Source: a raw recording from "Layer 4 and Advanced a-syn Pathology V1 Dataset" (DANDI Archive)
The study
Alpha-synuclein preformed fibrils, which seed Lewy-like aggregates, were injected into mouse primary visual cortex (V1), and neuronal calcium was imaged there in vivo: layer 4 at 3-6 months after injection, and other mice at an advanced stage of pathology.

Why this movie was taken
It is one of many runs collected to follow V1 activity after injection, not picked for its content, so it may be uneventful. Live Scnn1a-Cre:GCaMP8s mouse 1780, 4 months after injection; the file does not say whether it received fibrils or was a control. The run is labelled DG, read as drifting gratings; stimulus times are not stored. Two-photon imaging of GCaMP8s, mainly in layer 4 excitatory neurons, which brightens when they fire and does not label aggregates. Left: fluorescence, fixed contrast. Right: dF/F in the same field, against each pixel's 30th percentile in this clip, 0% (black) to +188% (white); speckle is noise, embossed edges are motion. Excerpt of raw frames 335-934 of 1500, taken at 10 Hz, 4 averaged per frame (0.4 s); 150 frames, 0-59.6 s. Rigidly aligned, smoothed, bleaching uncorrected. Spatial scale and depth not recorded.

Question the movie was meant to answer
Which labelled neurons change in calcium signal during the run, when, how strongly, and are the changes shared between cells?

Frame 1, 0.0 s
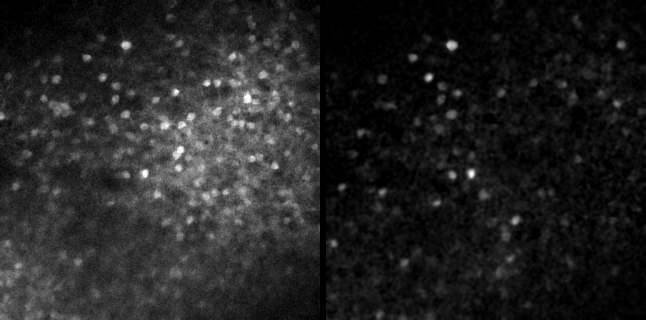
These are mostly layer 4 excitatory neurons of mouse V1, the main cortical targets of visual input from the thalamus. They also excite one another, are restrained by local interneurons, and pass activity on to layer 2/3. When a neuron spikes, calcium enters through voltage-gated channels and binds GCaMP8s; the signal then fades as calcium is cleared and the sensor releases it. In mouse V1 even a single action potential gives jGCaMP8s a large response (PMC10060165), but with 0.4 s frames spikes within a frame merge, so a transient shows that a neuron fired without giving a spike count. In other work, V1 neurons respond selectively to grating orientation and direction, so a drifting grating should recruit subsets, while running or arousal can raise many cells together. The run asks how such activity looks four months after injection, but this animal's treatment is unknown and aggregates are invisible here.

At the start the population is sparsely active. Dozens of somata are visible, crowded within a hazy glow that is probably neuropil and out-of-focus cells, yet only a scattered minority stands above its own baseline, and just a few strongly. Several cells that are bright in raw fluorescence, including one in the densest cluster, show little dF/F, so their brightness probably reflects sensor level or resting calcium. The active cells are scattered among quiet neighbours; whether they share a drive, one frame cannot tell.

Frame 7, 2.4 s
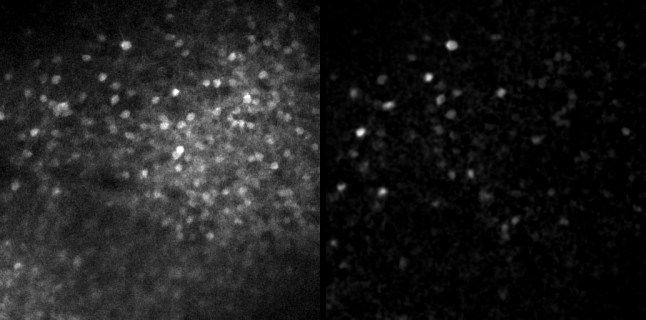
The active set is turning over: one small group of neurons takes up firing while another winds down. From about 1.2 s, a neuron on the sparsely labelled flank goes from weak to among the strongest dF/F in the field, peaking near 2.0 s and holding. A second below it strengthens over the same frames and a third above it follows by 1.6 s, so their onsets nearly coincide. Shared visual input or local excitation could explain that, but one episode without stimulus times cannot distinguish these from chance.

Meanwhile, the neighbouring pair prominent at the start fades steadily over 2.4 s. GCaMP8s usually decays faster than this, so their firing probably tapers rather than stops. Two upper cells weaken, then recover by 2.4 s, suggesting renewed spiking. Most somata stay quiet, but weak diffuse dF/F is raised across the field until 1.2 s and has more than halved by 2.4 s, so a shared neuropil signal is probably ending as the flank neurons take over.

One addition to the first note: bright cells with low dF/F may instead be active for much of the clip, raising their baseline.

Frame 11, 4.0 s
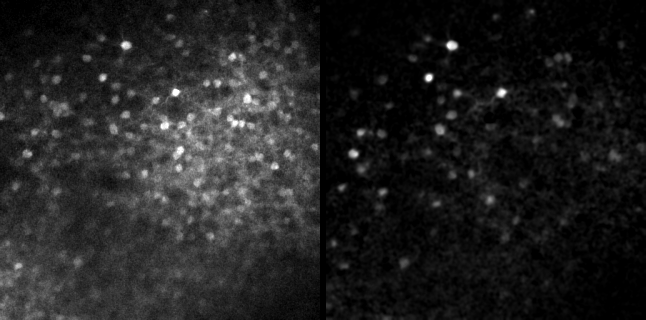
Firing keeps passing between individual neurons, and towards the end a weaker, more widespread signal joins it. Of the two recovering upper cells, the lower jumps by 2.8 s to near the top of the dF/F range and the other strengthens more modestly; both stay high through 4.0 s. Since GCaMP8s would decay in that time, they are probably still spiking. The earlier flank leader fades gradually while the neuron just below it rises by 2.8 s and holds, so even close neighbours follow different time courses.

From 3.6 s, faint diffuse dF/F spreads through the densely labelled region and, in proportion, through tissue with few cells. It is probably calcium in dendrites and axons plus out-of-focus cells. By 4.0 s one neuron at the dense region's edge brightens sharply, and a thin process, probably a dendrite, appears beside it. Spikes spreading back into that dendrite could explain this. The coincidence suggests shared visual or arousal-related drive; resting, non-firing cells keep their contrast, so a focus shift is an unlikely cause of the haze.

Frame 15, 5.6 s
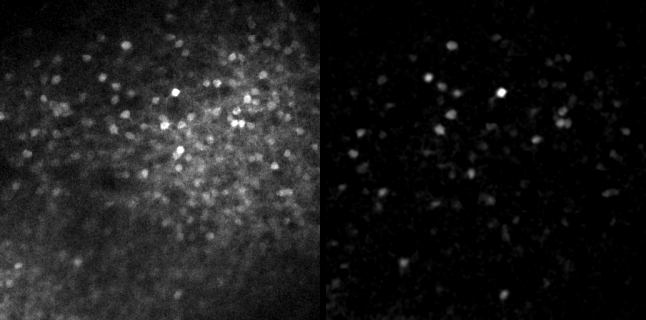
The widespread signal proves brief, while individual neurons keep firing on their own schedules. Diffuse dF/F lingers through 5.2 s, then largely disappears by 5.6 s although many somata stay bright. Resting cells keep their contrast across the drop, so it is more likely shared neuropil activity ending than a focus shift.

The neuron at the edge of the dense region remains near the top of the dF/F range throughout, so it is probably still spiking. At 4.8-5.2 s its process is seen joining the soma and forking, which strengthens the dendrite reading; it dims by 5.6 s while the soma stays bright, perhaps because the thin dendrite clears calcium faster.

The two upper cells decline gradually. Meanwhile, a tight cluster in the dense region and a neuron nearby strengthen by 5.2 s and outlast the haze, suggesting firing of their own. An isolated deep-flank neuron, far from them, had already risen at 4.4 s, so recruitment is staggered.

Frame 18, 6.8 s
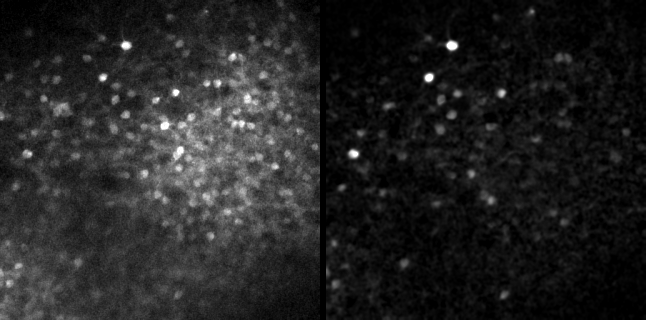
Firing returns to neurons that led a few seconds earlier, while the group that led at 5.6 s winds down. The two upper cells, declining at the last note, reverse: both rise by 6.4 s and reach the top of the dF/F range at 6.8 s, so they have probably fired a fresh burst. Fine processes become visible at the uppermost soma as it brightens, consistent with calcium also rising in its dendrites. The flank neuron that had held from 2.8 to 4.0 s fires again with a sharper step, mostly between 6.4 and 6.8 s. That the same three cells rise again within two frames hints at shared drive, though two episodes could still coincide by chance.

The dense-edge neuron holds to 6.0 s and then fades, as expected if its spiking has slowed, and the dense-region cluster falls away by 6.4 s.

Weak diffuse dF/F returns from 6.0 s, so the widespread signal had not ended cleanly at 5.6 s. Shared neuropil activity could explain this, since resting cells do not change with it.

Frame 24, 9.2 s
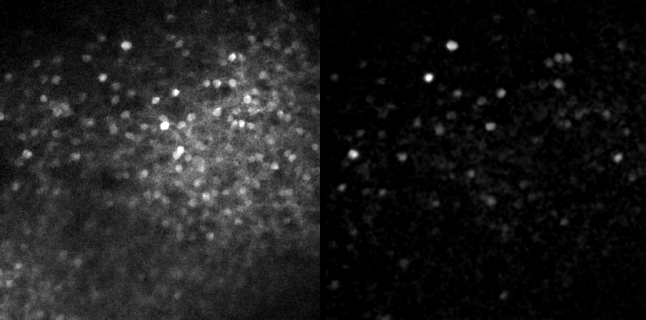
Activity now builds within the dense region while the earlier leaders keep firing. At the region's upper edge, an adjacent pair strengthens from 7.2 s to about 8.0 s, and a weaker neighbour joins. A neuron just below them rises between 7.6 and 8.4 s, and another at the far edge climbs from faint at 7.2 s to strong by 8.4 s. A second neuron on the dense region's near edge, distinct from the one that fired at 4.0 s, also climbs to moderate dF/F by 8.0 s. GCaMP8s rises much faster than these ramps, so spikes are probably accumulating over several frames. The overlapping onsets suggest partly shared input, perhaps visual, but the recruits are dispersed and many cells between them stay weak.

The two upper cells stay near the top of the range, implying continued spiking, though the uppermost starts to dim by 9.2 s. The flank neuron declines only slowly.

Diffuse dF/F is most evident around 7.2 s and mostly gone by 8.8 s, while the new somata persist. Their signals are therefore not simply neuropil contamination.

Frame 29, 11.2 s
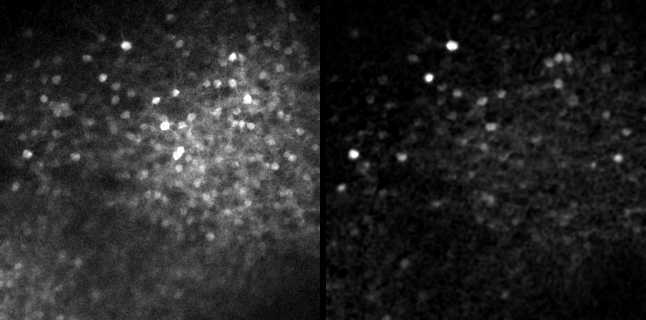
The population quiets and then fires again together. Through about 10.4 s most active neurons decline, including the uppermost soma, the flank neuron, the adjacent pair and the far-edge neuron, as expected if spiking slows and GCaMP8s decays. The second upper cell fades latest and least, so it probably keeps spiking.

At 10.8 s the uppermost soma and flank neuron rebound to near the top of the range. By 11.2 s the pair and far-edge neuron have strengthened too, and diffuse signal rises by about 18% in the dense region against 9% in cell-poor tissue. This is the clearest sign so far of activity shared by somata and neuropil, and stronger in the dense region than the earlier diffuse rises. Repeated visual drive or arousal fluctuations could produce it, but without stimulus times neither can be assigned.

Processes reappear at the uppermost soma, consistent with dendritic calcium. A focus shift is an unlikely cause: resting cells keep their contrast, and in the dense region one neuron dims at 11.2 s while its close neighbour brightens.

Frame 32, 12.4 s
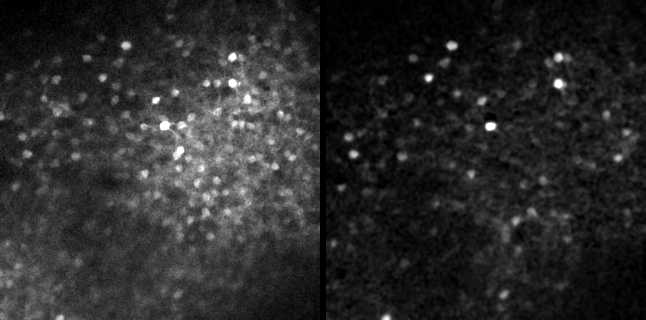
The shared episode resolves into a handoff: its early leaders taper while neurons in and around the dense region take over. A neuron on that region's edge, moderately active around 8 s, climbs from moderate dF/F at 11.2 s to the top of the range by 12.0 s and holds. It is not the edge neuron that fired from 4.0 s: that cell lies a little above it, nearer the sparse tissue, and stays weak here, so neighbours on the same edge fire in separate episodes. Fine processes appear beside the new leader at 11.6 s, consistent with calcium rising in its dendrites. The neuron below the adjacent pair rises over the same frames and also holds; one member of the pair strengthens at 12.4 s. The closely matching onsets of the first two suggest common drive, though again without stimulus times.

The flank neuron and the uppermost soma dim by 12.4 s, while several weaker cells deeper in the dense region emerge, as do two far below it. The dark rim above the edge neuron indicates slight motion, but its soma also brightens in raw fluorescence, so most of its rise is probably real firing.

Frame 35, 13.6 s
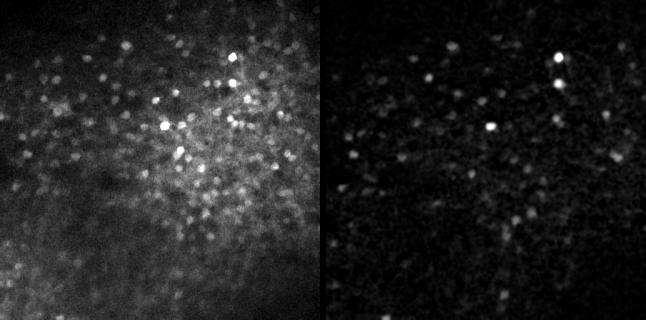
The third shared episode winds down to a small core of active neurons, as those on the sparse flank go quiet. The uppermost soma and several flank cells fade gradually from 12.4 s, as expected if spiking slows and GCaMP8s decays. The new edge neuron stays at the top of the dF/F range, so it probably keeps spiking. The processes beside it dim before its soma, much as happened in its neighbour at 5.6 s, which fits faster calcium clearance in thin dendrites.

One member of the adjacent pair jumps to the top of the range at 12.8 s and holds, while the neuron below it declines only slightly. Deeper in the dense region, a neuron appears faintly at 12.8 s and is clear by 13.2 s, with a weaker neighbour alongside. Diffuse dF/F falls by 13.6 s while these somata persist, so neuropil contamination cannot explain their rise. Once more, the shared signal fades before individual firing does.

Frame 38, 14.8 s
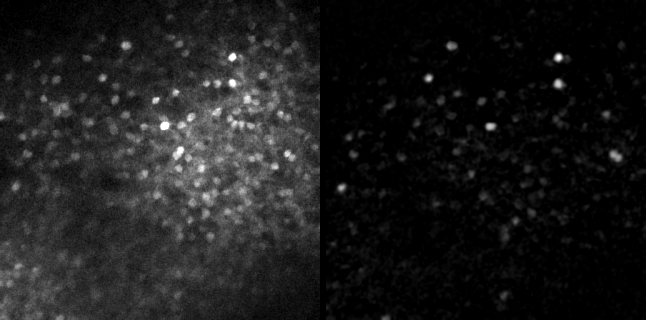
The core of active neurons winds down while a few distant cells start firing, so activity is redistributed rather than lost. The dense-edge neuron and the two other strongest cells fade gradually, most clearly from 14.4 s. GCaMP8s would usually clear faster, so their spiking is probably tapering, although clipping at the top of the dF/F range could hide an earlier fall. The neurons that had emerged deeper in the dense region also dim.

Meanwhile, two touching somata at the region's far edge strengthen from 14.0 s and stay bright, with only slight dimming by 14.8 s. Two widely separated flank neurons rise over the same frames, so the flank's quiet was brief. These near-matching onsets could reflect shared tuning to a visual stimulus, or chance.

Diffuse dF/F rebounds at 14.0 s to about the level it reached near 4.4 and 7.2 s, then falls low by 14.8 s. The new cells therefore start firing during a short neuropil episode and outlast it, so a brief shared input, visual or arousal-related, remains possible.

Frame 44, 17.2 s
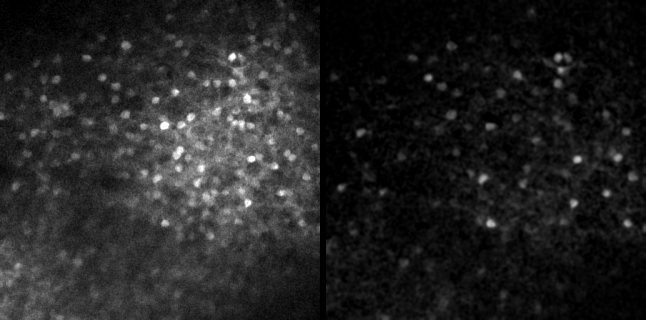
A near-silent population fires again through new members, in two waves. Through 15.6 s the upper cells, dense-edge neuron and far-edge pair keep fading, and neuropil signal nearly vanishes at 15.2 s. Between 15.6 and 16.0 s, three well-separated neurons on the far side of the dense region jump together, the strongest to the top of the dF/F range. Such steep onsets suggest brief bursts rather than the gradual accumulation seen near 8 s. Their decline by 17.2 s fits spiking slowing and calcium clearing.

Diffuse dF/F rises around these neurons from 16.0 s and spreads, making this another shared episode. At 17.2 s a second set lights up, mostly along the dense region's lower part, while the first set dims. Successive visual drive to differently tuned cells could explain this, but so could local recurrent excitation.

Branching processes and a small bright body also appear at the dense region's upper edge, between the adjacent pair and the neuron below it, although all three somata are only moderately bright and falling. That weakens a back-propagating-spike reading from them; another cell's dendrite, or a soma partly in focus, is plausible.

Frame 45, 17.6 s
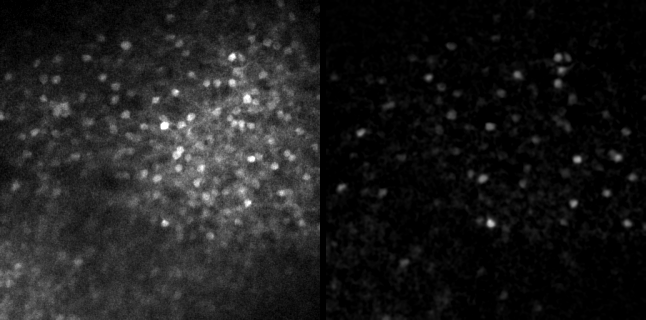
The second wave is already subsiding: neuropil activity falls within one 0.4 s frame, while most of the recruited somata dim only partly. Diffuse dF/F through the lower dense region drops sharply, but its neurons remain distinct, as in earlier episodes. Their partial fading is what calcium clearance would produce if the burst were brief and few new spikes followed.

One neuron at the region's lower edge holds its level, or brightens slightly, as the others decline, so it is probably still spiking. Several flank neurons also change little. Firing is therefore ending cell by cell, even though onset looked shared.

The branching processes at the dense region's upper edge weaken, but the small body they meet keeps its brightness, so it is probably an active cell lying partly in focus. A dark rim beside one dense-region neuron at 17.2 s has now gone and its soma looks rounder, so brief tissue motion probably exaggerated some of the haze and processes in that frame. The neurons that persist are less easily explained that way.

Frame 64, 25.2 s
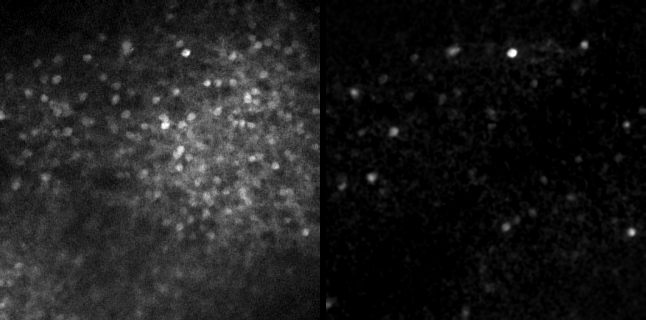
The shared episode dies out, the original leaders fire once more, and by 25.2 s signal has passed to scattered neurons, mostly at the margins. The lower-edge neuron that outlasted the second wave fades from 18.8 s and is nearly gone by 21.6 s. From 19.2 s the same two upper cells and flank neuron that led from the start rise together, the uppermost to near the top of the dF/F range by 20.0 s with short processes, consistent with calcium in its proximal dendrites. Their joint return points to a shared drive.

At 21.6 s somata and neuropil dim together, probably a broad lull in firing. A flank neuron then bursts alone, peaking at 22.4 s, and the second dense-edge neuron stays visible until 24.0 s, implying continued spiking.

Several flank neurons rise separately by 24.0 s. A cell at the upper margin, weak at 22.8-24.0 s, reaches the top of the range by 25.2 s, and a far-edge cell also strengthens. Diffuse signal stays low, which argues against an arousal surge. From about 22 s, however, resting cells begin to change and by 24-25 s the uppermost soma looks smeared, so the imaged plane is probably starting to shift and may exaggerate both the fading and the new cells.

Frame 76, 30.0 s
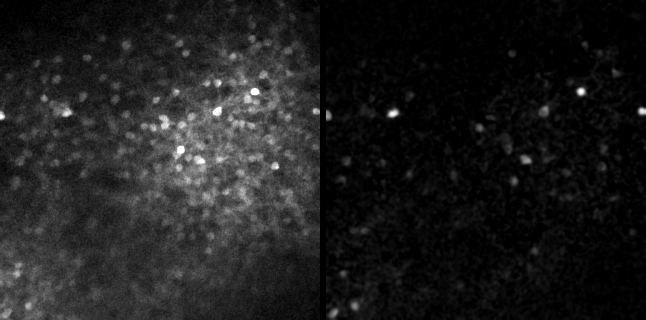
The population in view changes sharply, because the imaged plane has probably moved in depth as well as because firing changed. Between 25.6 and 26.4 s many resting, non-firing neurons fade or appear while the tissue barely shifts sideways. In the same frames two neurons in and beside the dense region come up together, each with a fine process; one emerges against the second dense-edge neuron, which fades. Their shared onset is therefore weak evidence of shared firing.

Their later courses say more. The new edge cell peaks near 26.4 s and is weak by 28.4 s. The other reaches the top of the dF/F range by 26.8 s and stays there through 30.0 s, far longer than GCaMP8s decay, so it is probably spiking persistently. Its process fades by 29.2 s while the soma stays bright, as in earlier dendrites. The upper-margin cell declines over several seconds.

At 28.4 s little else is strongly active. Resting cells are then steady, so the flank neuron that jumps to the top of the range by 29.2 s and the dense-region neurons that join by 30.0 s are probably real recruitment. Diffuse dF/F rises only slightly, favouring selective input over broad arousal. Two different cells at opposite field margins also brighten.

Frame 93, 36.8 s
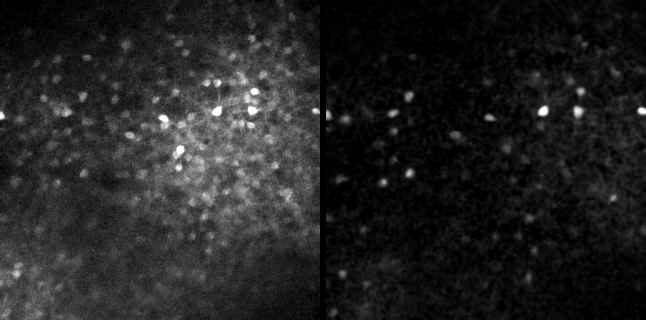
Firing is now carried by a small group of persistently active neurons, with new members joining before the first leader fades. The neuron at the top of the dF/F range since 26.8 s remains near it until 35.6 s, so it probably kept spiking; its dimming by 36.8 s suggests that it slows. By 31.2 s a neighbour in the dense region and a flank neuron jump to strong dF/F and a third neuron appears. Resting cells change further between 30 and 32 s, so a second small move of the imaged plane may sharpen these onsets. All three then stay active, though the neighbour dips before regaining its peak by 34.4 s, and the third strengthens only at 36.8 s; those later changes come when the plane is steady. The dense-edge neuron that came up at 26.4 s fires again, peaking at 34.8 s with its short process visible, consistent with dendritic calcium.

At 36.8 s diffuse dF/F spreads through the dense region as more flank cells brighten, possibly the start of another shared episode.

The two cells at opposite field margins are distinct neurons that are only partly coactive: one holds the top of the range for several seconds while the other rises and dips below it.

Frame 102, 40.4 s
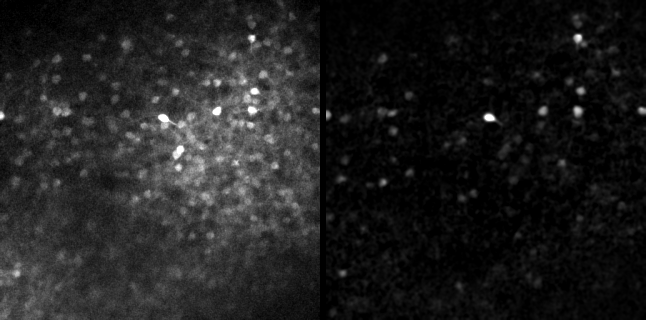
A few strong neurons still carry the firing, but the lead changes again. The neuron at the edge of the dense region, which had peaked near 34.8 s and sagged, climbs back to the top of the dF/F range by 38.4 s and stays there through 40.4 s. Its process reappears as the soma peaks, consistent with renewed spiking raising dendritic calcium, and remains faintly visible. This looks like a pause between bursts, not the end of its firing. The earlier leader, deeper in the dense region, stays at a moderate level instead of recovering, so the two follow separate courses.

The edge cell's strong neighbour in the dense region fades steadily from about 38.4 s, while the next neuron along stays bright until 40.0 s and dims only modestly. Between 39.2 and 40.0 s an upper neuron jumps to near the top of the range, a steep onset suggesting a burst.

Most flank cells dim, and the diffuse signal lingers to about 38.4 s, then weakens. The possible shared episode at 36.8 s therefore never builds, leaving selective firing on separate schedules. Resting cells are steady here, so these changes are probably activity.

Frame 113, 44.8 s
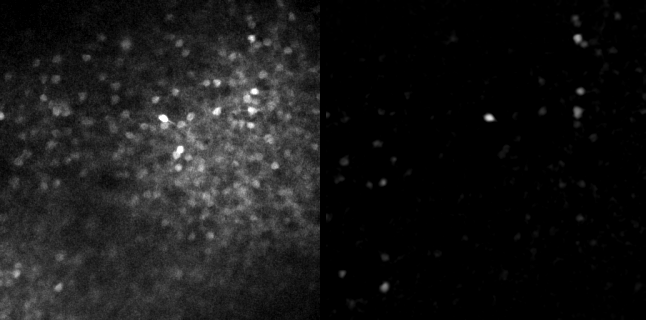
A small set of neurons keeps firing through most of this interval, with slow exchanges of membership rather than a shared burst. The dense-edge neuron and the upper neuron stay near the top of the dF/F range through 44.0 s, far outlasting GCaMP8s decay, so both are probably still spiking. Within the dense region, one neuron strengthens by 42.0 s and a weaker one nearby appears over the same frames, while a third close by gradually fades. Such divergence among near neighbours argues against one common drive to all of them. Far away on the deep flank, a neuron switches on by 41.2 s, strengthens and stays active.

Diffuse dF/F rises only weakly to 44.0 s. At 44.8 s it drops almost everywhere, even in cell-poor tissue, by about a tenth or more of the local brightness. Resting cells keep nearly the same contrast against it, so an overall brightness or focus change is unlikely; the widespread neuropil and out-of-focus signal has more probably fallen, while the leading somata remain active.

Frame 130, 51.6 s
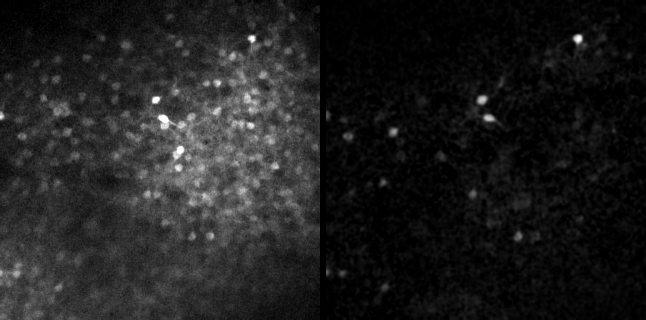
Firing narrows to a few persistent neurons, gains a new leader, then strengthens again alongside neuropil. The dense-edge and upper neurons stay active at 46.0 s but dim by 47.2 s; diffuse signal, low since 44.8 s, stays low until 51.2 s, so the neuropil lull lasts more than six seconds. By 48.0 s the neuron just above the edge cell has jumped from undetectable to the top of the dF/F range with a process extending from it, consistent with a burst raising dendritic calcium. The upper neuron peaks too, and a cell low in the dense region switches on, then gradually fades. Two dense-region neurons active at 44.8 s instead decline unevenly and are almost gone by 51.6 s, while a flank neuron that appeared by 46.0 s outlasts them. Resting cells shift partway back toward their early appearance from about 47 s, so a small change of plane may contribute to these gains and losses.

The new leader and edge cell weaken to about 51 s, then rebound at 51.6 s as the upper neuron brightens, processes reappear and diffuse dF/F spreads. Resting cells change little in that step, so shared drive probably explains the synchrony.

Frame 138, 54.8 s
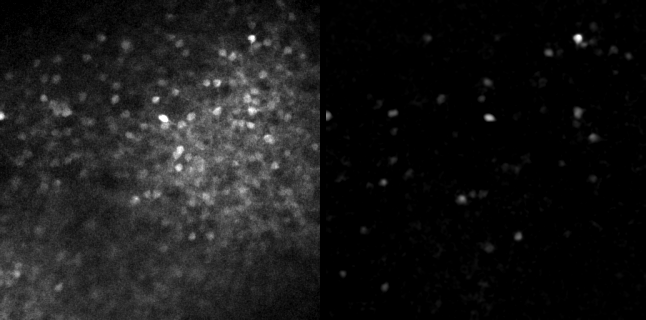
Firing broadens from a few persistent leaders to a larger, scattered set, in two steps. Between 52.0 and 52.8 s several neurons around the upper leader switch on nearly together, as do one above the leading pair beside the dense region and several on the flank. Such dispersed, near-matching onsets could reflect shared input, perhaps visual, but resting cells change in the same frames, so a small move of the imaged plane probably adds to the apparent synchrony. Then, from 53.6 to 54.4 s, when resting cells are steadier, two dense-region neurons and one at its lower edge join while the first recruits begin to fade, as expected if their bursts were brief.

The upper neuron regains the top of the dF/F range by 53.2 s and holds it, so it is probably still spiking. The edge neuron peaks at 52.0 s and stays strong, though its process fades by 54.8 s. The neuron above it dims steadily, so the pair's shared rebound does not last.

Diffuse dF/F has mostly faded by 52.8 s, just as more somata appear, but returns at 54.0-54.4 s with the second step before nearly vanishing at 54.8 s. The second group thus joins during a brief neuropil rise, a hint of shared drive.

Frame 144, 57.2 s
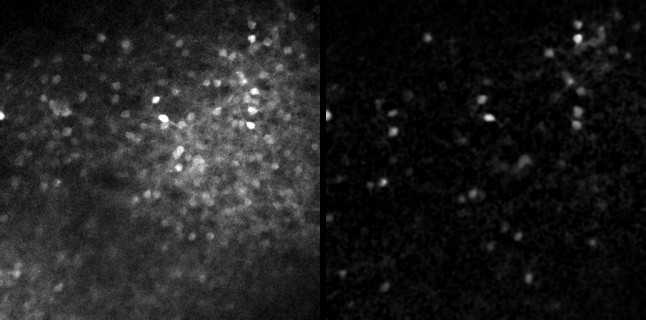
Firing contracts, then rebuilds around the same leaders with a largely different set of followers. The dense-region recruits and the lower-edge neuron fade through 55.6 s, consistent with brief bursts ending. The neuron above the edge cell then jumps between 55.2 and 55.6 s as the edge cell strengthens and processes appear beside them, so this pair has probably burst together again. It soon dims partly while the edge cell and the upper neuron stay strong.

From 56.0 s, recruitment spreads: a vertical row of dense-region neurons strengthens and a flank cell emerges. By 56.4 s a neuron just above the upper leader, another far below the dense region and a broader dense-region signal, probably overlapping cells, have joined. A small bright body with radiating processes persists to 57.2 s, so momentary motion is unlikely; it may be a dendrite or a partly focused cell.

Diffuse dF/F rises with them, suggesting shared drive, but resting cells also change between about 55 and 57 s, so a small move of the imaged plane probably helps bring some of these cells into view.

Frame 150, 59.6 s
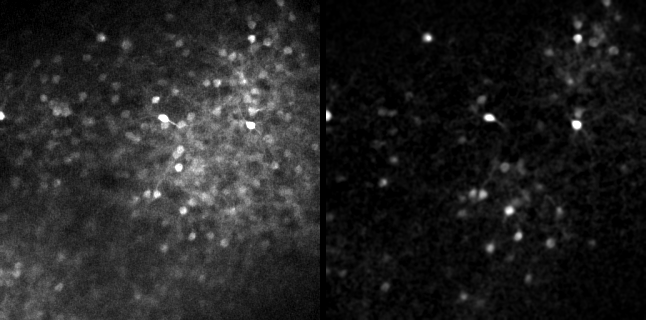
The clip ends with a new local recruitment in the dense region while the older leaders keep firing. The edge cell stays at or near the top of the dF/F range with its process visible. A touching pair low in the dense region is clear by 57.6 s and persists, and an isolated upper flank neuron strengthens by 58.0 s and holds, whereas two earlier flank cells and the broader dense-region signal fade.

Between 58.8 and 59.2 s, the lowest neuron of the vertical row jumps to the top of the range with fine processes radiating from it, consistent with a burst raising dendritic calcium. Several lower dense-region neurons switch on in the same step, and some strengthen further by 59.6 s. Neuropil signal rises too, so shared visual or recurrent input is likely. A focus shift may help reveal processes, but the row neuron's immediate neighbour dims, so it cannot explain everything.

Overall, sparse, staggered firing alternates with partial coactivity; neither pathology nor stimulus tuning can be inferred.

